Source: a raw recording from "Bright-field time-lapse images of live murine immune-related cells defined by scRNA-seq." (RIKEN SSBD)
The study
The depositors filmed single live mouse cells without labels, isolated them with an automated cell picker and profiled each by single-cell RNA sequencing, which gave each cell its type. One set covers three cell lines (T cell, leukemia, hematopoietic progenitor), the other primary blood mononuclear cells (CD4+ T, CD8+ T and B cells).

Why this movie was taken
It is one of many recordings in a collection pairing bright-field movies with sequencing-defined cell types; it was not chosen for any event. It shows one cell assigned to the T cell line, apparently imaged in a mixture of the three lines (inferred from the file name). Greyscale transmitted light, Nikon Ti2-E, 20x objective, one focal plane; brightness is optical contrast and depends on focus, not a reporter. 30 frames, 1 min apart, 0 to 29 min. The field is a 32 x 32 µm crop, enlarged 4x from 100 x 100 pixels (0.08 µm per pixel as shown), with fixed contrast. The crop appears re-centred on the cell in each frame, so travel cannot be read. No treatment or control is recorded; medium, temperature and substrate are unknown.

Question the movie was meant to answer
What do the outline, size and internal bright-field texture of a live T-line cell look like over 29 min, and do they change?

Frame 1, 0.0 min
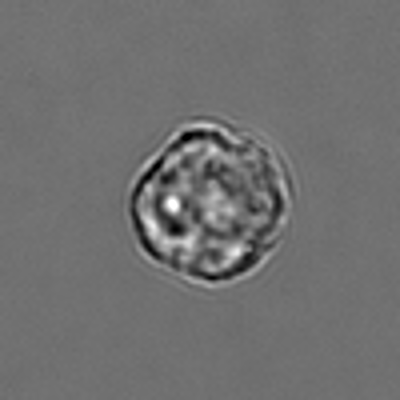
This is a single mouse cell assigned by its RNA profile to a T cell line, living unlabelled among two other blood-derived lines. In lymphocytes generally, a large nucleus fills much of the cell, leaving a narrow cytoplasm with mitochondria, vesicles and sometimes lipid droplets. Beneath the membrane, an actin-myosin cortex provides the tension that rounds the cell. Where the cortex pushes, actin polymerisation extends ruffles or lobes; where it weakens or detaches, internal pressure can inflate blebs. The recording asks how steady this outline, size and texture are over half an hour, on a cell later sequenced.

At the start the cell appears intact, with a continuous, well-defined boundary. It is about 12-13 µm across, larger than a typical resting mouse T cell and plausible for a growing line. It is not a perfect sphere: flattened stretches meet at blunt corners, and one flank carries a broad, low lobe with a fainter edge, set off by notches, so cortical tension or protrusion is probably uneven. Across from the lobe lies a highly refractile body roughly 1 µm wide, perhaps a lipid droplet or vesicle. The mottled interior shows no clear nuclear border, and one frame cannot reveal whether the lobe is growing, retracting or stable.

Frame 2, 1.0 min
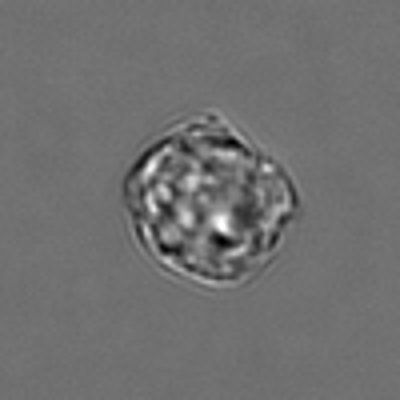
The T cell's edge is changing shape, probably by active remodelling: within one minute it has gained a peaked, thin-looking cap reaching roughly 2 µm beyond a dark arc that may mark the denser cell body. A nearly straight margin joins this cap to the flank lobe, which is now blunter and more angular, and a faint rim has appeared on the opposite flank. Actin polymerisation pushing out thin folds or ruffles is probably responsible, since the angular outline fits a smooth, round, pressure-driven bleb less well. Either process could act this quickly, and one focal plane cannot rule out rolling or a change in height.

The cell's outline is about 1 µm wider, more likely from spreading or thin edges coming into view than from growth. The interior is also rearranged: a refractile body now lies nearer the centre, about 4 µm from the earlier one. If it is the same body, the cell may have rotated or its contents flowed; otherwise, another has come into focus.

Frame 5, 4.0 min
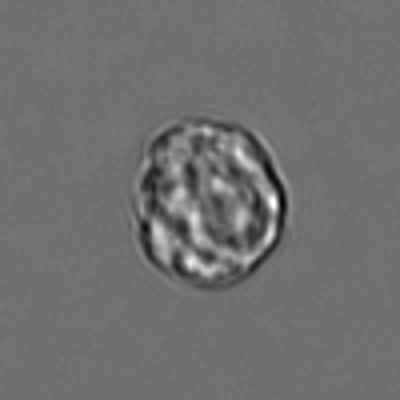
The T cell no longer shows the folds it carried at 1 min and now has a more compact, oval outline. By 2 min the peaked cap and flank lobe had given way to a lower, broad shoulder. At 3 min the cell looked rounder and pale-edged, partly through focus, with a small notched lobe elsewhere on its margin, and by 4 min that lobe was no longer distinct. Actin disassembly and myosin-driven cortical tension may pull folds in while new ones form elsewhere. However, the internal pattern cannot be matched from one minute to the next, so turning over could equally carry folds out of view. In T cells with reduced Arp3, a bleb expands in about 19 s and retracts in about 32 s (PMC7028084), so whole protrusions could also come and go between frames.

Cell width fell from about 14 to 12 µm, rose to 13, then returned to 12, which supports reversible shape change rather than growth. The strongly refractile central body was lost from view by 2 min, so it probably moved or left focus. At 4 min a bright band partly encloses an oval region about 6 by 7 µm, possibly part of the nucleus with cytoplasm around it. The heavier dark margin on that side may reflect a steeper edge or a focus change.

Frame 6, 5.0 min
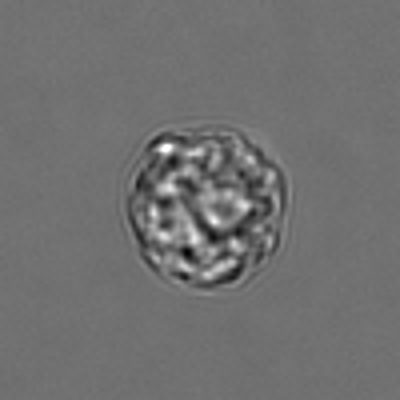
The T cell has gone from an oval to a nearly round outline, about 12.4 by 12.8 µm compared with 12 by 13.7 µm a minute earlier. One axis shortened as the other widened slightly, which suggests that cortical tension redistributed the cell's contents without a clear change in size, though an elongated cell turning in place could look similar. The edge is still not smooth. Shallow scallops along one flank suggest low ruffles or folds continuing on a compact body.

The heavy dark margin has thinned and a pale halo now surrounds the cell, so its height relative to the focal plane has probably shifted. The 6 by 7 µm oval is no longer distinct, which weakens its reading as nucleus. A smaller region, about 4 µm across and bordered by a dark V-shaped line, could be a nuclear lobe or a surface fold seen face-on. A refractile body about 1 µm wide now sits near the margin, but cannot be matched to the earlier ones.

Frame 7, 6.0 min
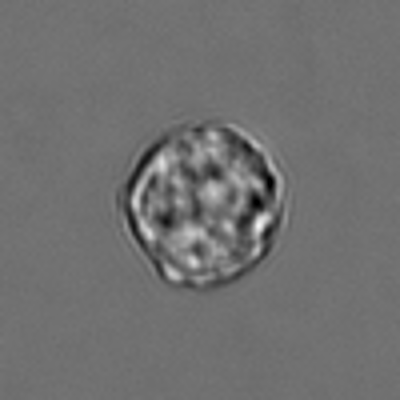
The T cell keeps its compact, nearly round body but its edge has changed again. The scallops seen a minute ago have smoothed, while a small blunt corner now projects at the end of a straightened flank. Within it, a pale margin about 1 to 1.5 µm wide lies outside a faint inner arc, as expected for a low fold or shallow bleb over the denser cell body. Local actin-driven protrusion is the likelier cause given the angular shape, but rolling could bring an existing fold into profile. On the opposite side, another pale rim lies outside a dark band, ending near a notch. At about 13 µm across, the cell shows no clear size change.

The dark V-shaped line and the region it bordered are gone. This does not decide between a surface fold and a nuclear lobe, because the rest of the internal pattern has been replaced too and the interior looks softer while much of the rim is crisp. The focal plane probably now cuts the cell at a different height, or the cell has turned. The refractile spot now beside the notch cannot be identified with the earlier marginal body.

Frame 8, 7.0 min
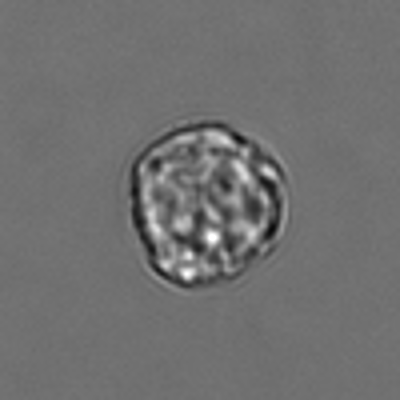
The T cell carries a fold along the flank that already showed a pale rim, a notch and a refractile spot a minute ago, so this stretch of cortex has probably stayed uneven rather than newly become active. The fold now appears as a narrow crescent, roughly 1 to 1.5 µm wide, overlapping the body. A notch marks one end and a small faint flap the other, with dark and bright arcs between them. This layering fits a ruffle or fold lying along the cortex better than a smooth bleb. Actin assembly may have raised it further, though a slight turn or focus change could have brought it into sharper profile. The earlier blunt corner is replaced by a broader rounded end. At about 12.4 by 13.4 µm, the cell shows no clear net growth.

Several refractile bodies, up to about 1 µm across, now appear toward that rounded end, possibly vesicles or lipid droplets. The edge and interior both look sharper, so a focus shift may have revealed them; clustering or new formation cannot be claimed.

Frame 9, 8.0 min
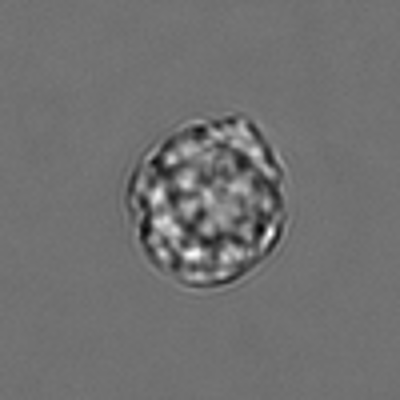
The T cell now shows a larger fold beside the flank where the crescent lay a minute ago. It forms an angular corner with a nearly straight outer edge about 5 µm long, standing roughly 2 µm beyond a dark arc that probably marks the denser body. Actin assembly may have extended the crescent or built a new fold next to it. The fold resembles the cap at 1 min, which could mean that the cell rebuilds thin folds repeatedly, or that one lasting fold comes back into profile as the cell turns; the internal pattern cannot be matched with that of a minute ago to tell these apart.

A thinner crescent, about 1 µm wide, now ends at a notch on the opposite flank, so more than one part of the cortex is ruffled. At about 12.5 by 13.6 µm, the cell shows no clear growth.

Inside, a roughly 7 µm region is now partly bounded by dark arcs, with bright granules mostly outside it. It could be nucleus ringed by organelle-rich cytoplasm, but a focus change may have produced this pattern. The earlier refractile bodies cannot be matched individually.

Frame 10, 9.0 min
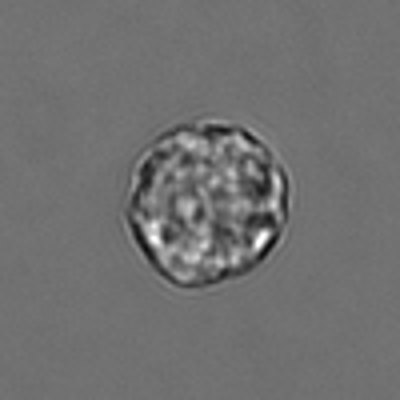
The T cell no longer shows the angular fold it carried a minute ago, and that shoulder now curves smoothly into the body. Next to it, beyond a small notch, a shallower crescent about 1 µm wide and 4 µm long lies along the flank. The fold may have collapsed while actin built another beside it, it may have slid along the cortex, or the cell may have turned it out of profile. The opposite flank has lost its notch and now runs nearly straight from a blunt corner, so its crescent has probably flattened into the edge.

A bright streak by the margin lies about 1 µm from one seen a minute ago, but a second, similar streak now mirrors it on the other side of the cell. Such streaks are therefore probably produced by the sloping edge rather than by organelles, and cannot show whether the cell has rotated. The cell is rounder, about 13 by 13.1 µm, without clear growth.

The dark arcs around the 7 µm region have broken up, so reading it as nucleus remains unsupported; a focus shift could also hide it.

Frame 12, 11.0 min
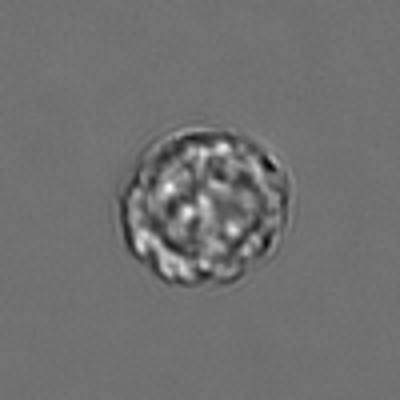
The T cell now has a long stretch of its margin divided into several rounded lobes, a coarser pattern than the single folds seen so far. At 10 min this stretch was low and nearly continuous, so the lobes came into profile within a minute. They are roughly 2.5 to 5 µm wide, separated by notches, and lie outside a dark arc that probably marks the denser body. Their rounded shape makes pressure-driven blebbing more plausible than before: blebs in T cells with reduced Arp3 are about 3 µm across and expand within about 20 s (PMC7028084). Bright, uneven texture within the lobes also fits overlapping actin-built ruffles, and rolling could have exposed folds already there, since the interior cannot be matched with that at 10 min.

The cell still measures about 12.3 by 13.5 µm, so its surface was rearranged without clear growth. The arc bounds a region about 9 µm across, a better-outlined candidate for nucleus than before, though the overlapping lobes could produce the same border. A pair of bright bodies about 2.5 µm apart resembles a pair 2.2 µm apart at 10 min, but their identity is unproven.

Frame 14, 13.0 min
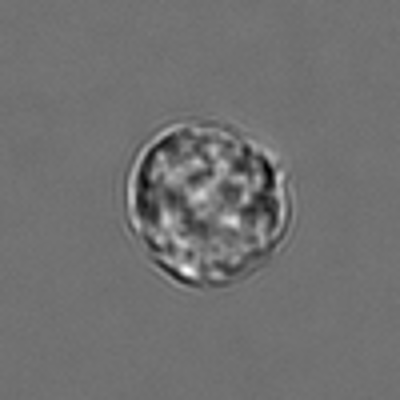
The T cell has lost its rounded lobes and returned to a compact, nearly round body, with edge irregularities now on other parts of the cortex. By 12 min the lobed margin was a smooth, slightly angular curve, while a crescent about 1 µm wide had become distinct on the opposite flank, where a thin fold was perhaps already present. From 11 to 12 min part of the internal pattern kept its place, including one bright body that moved only about 0.2 µm. The lobes were therefore probably drawn in where they stood, by myosin-driven tension, rather than rolled out of view. Retraction within a minute fits either blebs or ruffles, so it does not settle their origin.

By 13 min that crescent had shrunk to a low, notched edge, and a short flap about 4 µm long lay near the former lobes; here the pattern match is weaker, and rolling remains possible. The cell stays about 12.5 by 13.3 µm, without clear growth. The arc around the 9 µm region vanished with the lobes while some of the interior stayed recognisable, so it was more likely their overlapping border than the nucleus. The paler rim and darker inner margin at 13 min suggest a focus shift.

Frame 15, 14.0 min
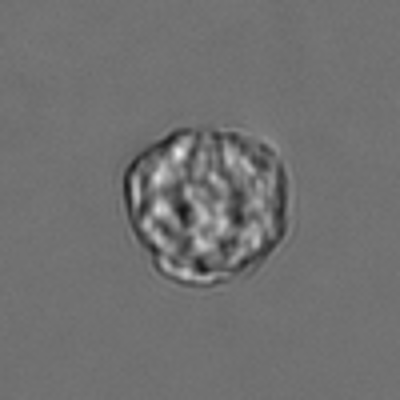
The T cell is folding its surface again and has gone from nearly round to angular, with straighter flanks meeting at blunt corners. Where the short flap lay a minute ago, a shallow lobe about 6 µm long and 1 to 1.5 µm deep now stands outside a dark inner border, with a clear notch at one end. The flap has probably widened as actin extended the fold, although a low bleb or rolling could give the same profile.

On the opposite side, several nearly parallel dark lines run about 3 µm inward from the margin. They are probably pleats or ruffles on the cell surface seen face-on, perhaps gathered by cortical contraction; internal fibres cannot be excluded. The pale rim has turned dark, so a focus shift may have revealed pleats already present.

At about 13 by 12.6 µm, the cell shows no clear growth, and no nuclear border is distinct.

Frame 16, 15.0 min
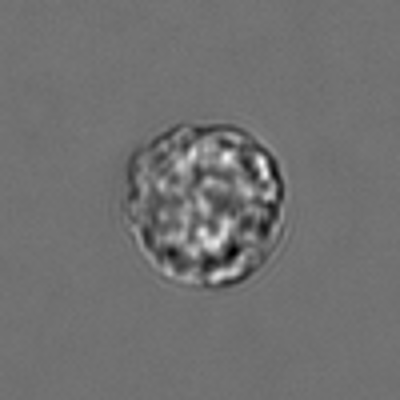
The T cell has smoothed its angular flanks into a rounder outline. The shallow lobe has lost its notch and now blends into a continuous curve. A bright band about 3 µm long just inside that margin could be a remnant of the lobe, but cannot be matched to it with confidence. Cortical tension probably flattened the fold, though rolling could have turned it out of profile.

The pleat-like lines have also gone within a minute. This alone does not favour transient surface pleats over internal fibres, because the whole internal pattern has been replaced and a turn or focus change would remove either. Near their former position, a low shoulder about 4 µm long now ends at a small notch, so the edge is still ruffled there. The adjoining flank has exchanged its heavy dark border for a faint, uneven one while the opposite flank stays dark, perhaps because the cell has tilted or its edge has thinned locally.

At about 12.6 by 13.1 µm, the cell shows no clear growth, and its mottled interior still reveals no nuclear border.

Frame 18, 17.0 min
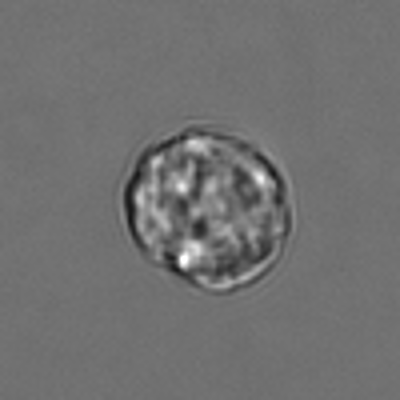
The T cell is reshaping its edge around a compact body while holding nearly the same orientation. From 15 to 16 min and from 16 to 17 min its internal pattern stays partly recognisable after a turn of only about 10°, and a bright streak beneath one flank moves about 1 µm and then 0.3 µm. Rolling is therefore less likely than in earlier minutes, and the edge changes are probably local. By 16 min the uneven shoulder and its notch had smoothed, and a thin straight flap stood on another flank. By 17 min the flap had given way to a flattened, slightly indented stretch. Next to it, a smooth crescent about 7 µm long and up to 1 µm wide now lies outside a dark inner arc. Cortical tension probably drew in the flap while actin built a low fold alongside; the smooth contour also fits a shallow bleb.

A strongly refractile body about 1 to 1.5 µm wide sits beside the indentation, possibly a vesicle or lipid droplet, though a sharply curved membrane could also focus light there. At 16 min a bright band partly bordered a smoother region, as cytoplasm around a nucleus might; by 17 min only part of the band remained.

The cell narrowed to about 12.3 by 13 µm, then reached about 13.3 µm across both ways, within its earlier reversible range.

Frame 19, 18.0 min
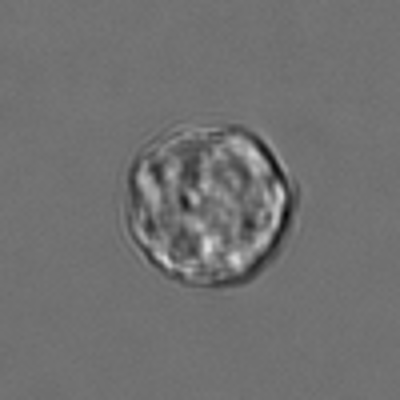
The T cell has flattened its smooth crescent and filled out the indentation beside it, returning to a rounder body with one blunt corner. Its internal pattern is still partly recognisable after a turn of about 20° and a shift of about 1 µm, so the cell has turned a little rather than rolled over. Cortical tension therefore probably flattened the fold while internal pressure pushed the dented stretch outward, and such a quick reversal suggests the dent was not a fixed feature. On another flank, a faint double edge about 6 µm long and under 1 µm wide now lies along the margin, probably a new low fold.

The heavy border has switched sides, fading beside this double edge and thickening on the opposite flank. A 20° turn in the plane is too small to carry it there, so the cell has probably also tilted, or its edges have changed slope.

The strongly refractile body is no longer bright; allowing for the turn, one of two dimmer spots lies close to where it should be, so it may have moved slightly out of focus. At about 13 by 13.7 µm, the cell shows no clear growth.

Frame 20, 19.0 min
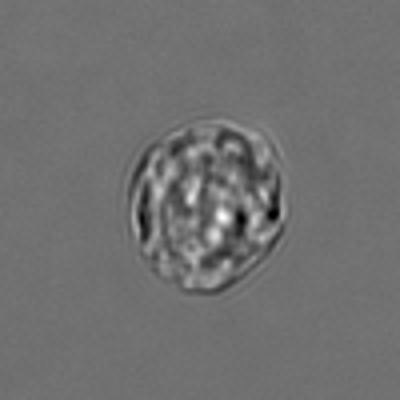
The T cell has lost its rounded outline and shows folds on several parts of its cortex at once. Where the heavy, smooth border lay a minute ago, a pale lobe up to about 2 µm deep now stands outside a curved dark arc. It ends near a small notch, beyond which the margin runs almost straight for about 7 µm. On the opposite flank, a dark crescent about 5 µm long lies just inside a thin bright rim, probably the groove beneath another low fold. Actin assembly may have raised these folds while uneven tension flattened the straight flank, and the lobe could also be a shallow bleb. Unlike the previous three minutes, the internal pattern can no longer be matched, so a larger turn could have brought existing folds into profile.

The cell now measures about 12.6 by 14 µm, longer on one axis but narrower on the other, so it changed shape without clear growth. Two bright bodies, each about 1 µm wide, now sit near the centre. They could be vesicles or lipid droplets, but stronger contrast throughout the interior suggests a focus change, and they cannot be matched to the earlier spots.

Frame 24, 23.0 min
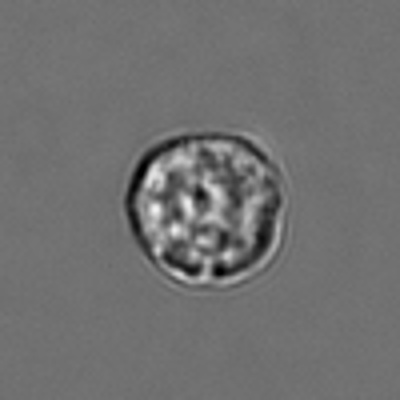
The T cell has lost its elongated form and settled into a compact body, about 12.5 by 12.1 µm, while continuing to remodel its edge. By 20 min the large lobe had given way to an angular outline with several notches. Most were smoothed by 21 min, and an indented shoulder distinct at 22 min had filled out by 23 min. Cortical tension probably drew these folds in while actin raised others. A pale crescent about 1 µm wide now borders one side outside a dark arc. A narrow bright gap splits that arc, perhaps where two folds meet.

A refractile body near the centre moved less than about 0.5 µm per minute from 20 to 23 min, and at 21 and 22 min a second one lay 3.6 µm from it, also nearly fixed. From 21 to 23 min the surrounding pattern is recognisable after turns of only 10 to 20° a minute. The cell was therefore not rolling much, and its edge changes in these minutes were probably local. By 23 min the first body is dimmer and the second cannot be seen, while the border is heavier, which suggests a change in height or focus. No nuclear border is clear.

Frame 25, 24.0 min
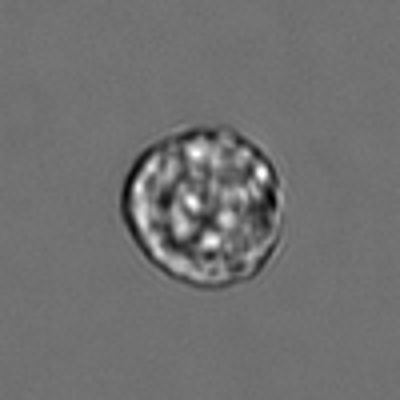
The T cell no longer shows the groove beneath its low fold, although its outer edge has not visibly been pulled in. The dark arc and the bright gap that split it are gone, yet the margin there lies within about 0.3 µm of its former position. Cortical tension may have flattened the fold against the body, or cytoplasm may have filled the space beneath it, but a focus change could also hide the groove. Farther along the margin, a short, nearly straight facet about 4 µm long now ends at a blunt corner, so the edge is still being reshaped.

Several refractile bodies, each about 1 µm wide, now stand out inside, probably vesicles or lipid droplets. The one near the centre lies about 0.4 µm from its place a minute ago, and a second lies within 0.5 µm of the body seen at 22 min but not at 23 min, with the same 3.6 µm between them. They are probably the same two bodies, the second having passed out of focus and back, so the cell has kept nearly the same orientation. New formation need not be invoked. The cell measures about 12.9 µm both ways, without clear growth, and no nuclear border is distinct.

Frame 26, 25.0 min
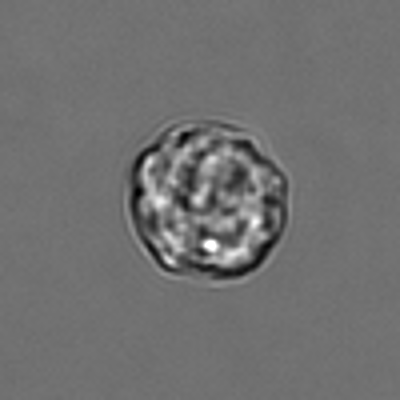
The T cell has broken its nearly smooth outline into low lobes on several sides within a minute, so its cortex is being reshaped at many sites at once. At one end, a pale cap about 7 µm long and just over 1 µm deep now lies outside broken dark arcs. Beyond a shallow indentation next to it stands a broader bulge, and a blunt corner has formed on the far side. The short straight facet has rounded out. Local actin assembly probably raised these folds while tension dented the cortex between them; shallow blebs could contribute to the rounder contours.

The brighter refractile body has stayed within about 0.3 µm of its previous position, and the dimmer one nearer the centre within about 0.5 µm, keeping 3.6 to 3.9 µm between them. The cell therefore probably did not roll as these lobes appeared, which makes this one of the clearer cases of true cortical reshaping. Other bright bodies have disappeared, and the heavier border suggests some focus change. At about 12.6 by 12.5 µm, the cell shows no growth, and no nuclear border is clear.

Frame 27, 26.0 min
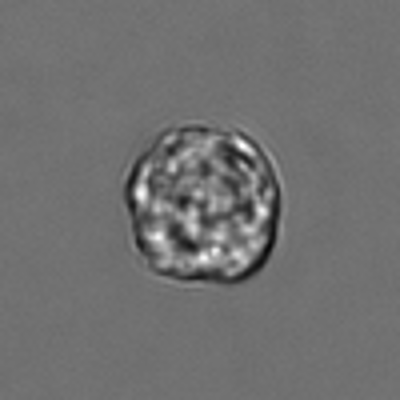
The T cell has filled out the indentation between its cap and the neighbouring bulge, replacing them with one smooth, convex flank. Just inside this new edge, a bright streak about 2 µm long lies beside short dark arcs that run roughly parallel to the margin. These may be grooves where a fold has spread over the former dent, probably by actin-driven extension. Internal pressure pushing the cortex outward, or rolling, could also explain the change.

Elsewhere the cortex is still uneven: on the opposite flank a low bulge now ends at a small notch, next to a straighter stretch, so remodelling has shifted rather than stopped.

The single refractile body has given way to two smaller bright spots about 1 µm apart. Either a clustered pair has come into focus or different bodies are showing; one vesicle or droplet dividing cannot be claimed. This weakens the recent argument against rolling. At about 12.2 by 12.4 µm, the cell shows no growth, and no nuclear border is clear.

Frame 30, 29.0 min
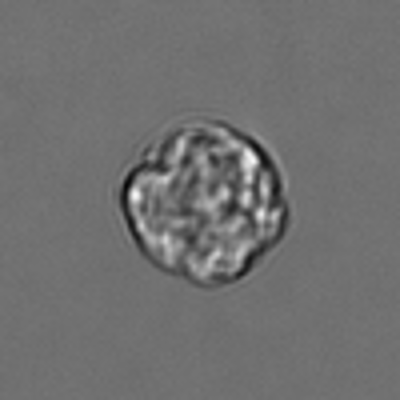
The T cell ends the recording with another burst of cortical folding, after briefly smoothing itself. By 27 min the notched bulge had merged into a rounder outline. At 28 min the cell was slightly angular with a low pale cap, and within the next minute several rounded lobes appeared. The deepest cleft, its dark border running about 2 µm inward, undercuts one lobe beside a small faint flap. On the opposite side, notches separate two lobes about 4 to 5 µm wide. As at 11 min, local weakening of the cortex with pressure-driven bulging is plausible, but actin-built folds with contraction between them fit the cleft and textured lobes equally well.

The cell hardly turned while it smoothed: from 26 to 28 min its internal pattern is recognisable after a turn of about 10° and then almost none. The match from 28 to 29 min is weaker but also needs little turn, so the final lobes were probably raised locally, although rolling cannot be excluded.

The outline is now about 13.3 by 13.6 µm without covering more area than in earlier minutes, so sustained growth is not supported. Across 29 min, the cell repeatedly changes the shape of its edge while staying compact and apparently intact, with no division. Its mottled texture keeps changing, partly through focus, and never resolves a reliable nucleus.

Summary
This T-line cell behaves as a compact body under cortical tension whose surface is continually refolded. Actin assembly probably raises thin folds and myosin-driven tension probably flattens them, while pressure-driven blebs may contribute to the rounder lobes. No molecule is labelled, so these roles come from other work. Frames a minute apart cannot follow single protrusions: blebs in T cells with reduced Arp3 expand in about 19 s and retract in about 32 s (PMC7028084).

The cell began with one broad flank lobe (0 min), showed a peaked cap at 1 min and was compact by 4-5 min. A flank already uneven at 6 min carried a crescent at 7 min; a larger angular fold beside it at 8 min was gone by 9 min. Several rounded lobes appeared at 11 min and were lost by 12 min. Pleat-like lines showed at 14 min only. The cell lengthened to about 14 µm at 19 min, was compact again by 23 min, formed low lobes at 25 min and ended deeply lobed at 29 min. It stayed apparently intact and did not divide.

Rolling could explain much of the change in the first ten minutes and at several later steps, because the internal pattern there cannot be matched from minute to minute. It is less likely at 11-12, 15-18, 21-23 and 26-28 min, when part of the pattern persists with turns of 20° or less, and up to 25 min, when two refractile bodies first seen together at 21 min still keep their places. Edge changes in those minutes are the best evidence for true cortical remodelling.

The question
The movie answers this partly. The outline is compact but uneven, and it changes within single minutes: compare 0, 7, 14, 19 and 29 min, or the 10-13 min sequence. Size is steadier, mostly 12-14 µm across, with a projected area that stays within about 7% of its mean and shows no trend, although one plane cannot give volume. The interior is mottled with refractile bodies about 1 µm wide. Most of its pattern is replaced within a minute or two, but focus and rotation cannot be fully separated from real rearrangement. No frame resolves a reliable nucleus. Three other recordings of this line also show mostly rounded cells with changing edges, somewhat larger than this one, whereas two leukemia-line cells are often elongated with a distinct end. So few cells, filmed with different edge contrast, cannot establish what is typical of each line.

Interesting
1. Several lobes appeared together at 11 and 29 min, between periods of smaller folds. Cortical contractility might rise in bursts, but two strong episodes prove no rhythm; confidence is low. Imaging actin and membrane every few seconds would separate blebs, where membrane advances before actin arrives, from ruffles. ROCK inhibition would test contractility; Arp2/3 inhibition alone would be hard to read, because partial loss of Arp2/3 activity itself makes T cells bleb (PMC7028084).

2. Edge irregularities kept changing site without a visibly lasting front, as expected of an unpolarised cell. I am moderately sure that the cortex itself changed in the minutes when the interior held its orientation, and unsure elsewhere. Surface-bound beads would report rotation throughout, and ICAM-1 with chemokine would test whether the cell can polarise.

3. Parallel lines about 3 µm long at 14 min were gone a minute later, along with the rest of the internal pattern. They could be surface pleats or aligned microvilli, which reach several µm in lymphocytes and add surface area (PMC7516127), but a turn or defocus would hide internal fibres just as well; confidence is low. Membrane-dye z-stacks during mild osmotic swelling would show whether such pleats exist and unfold.

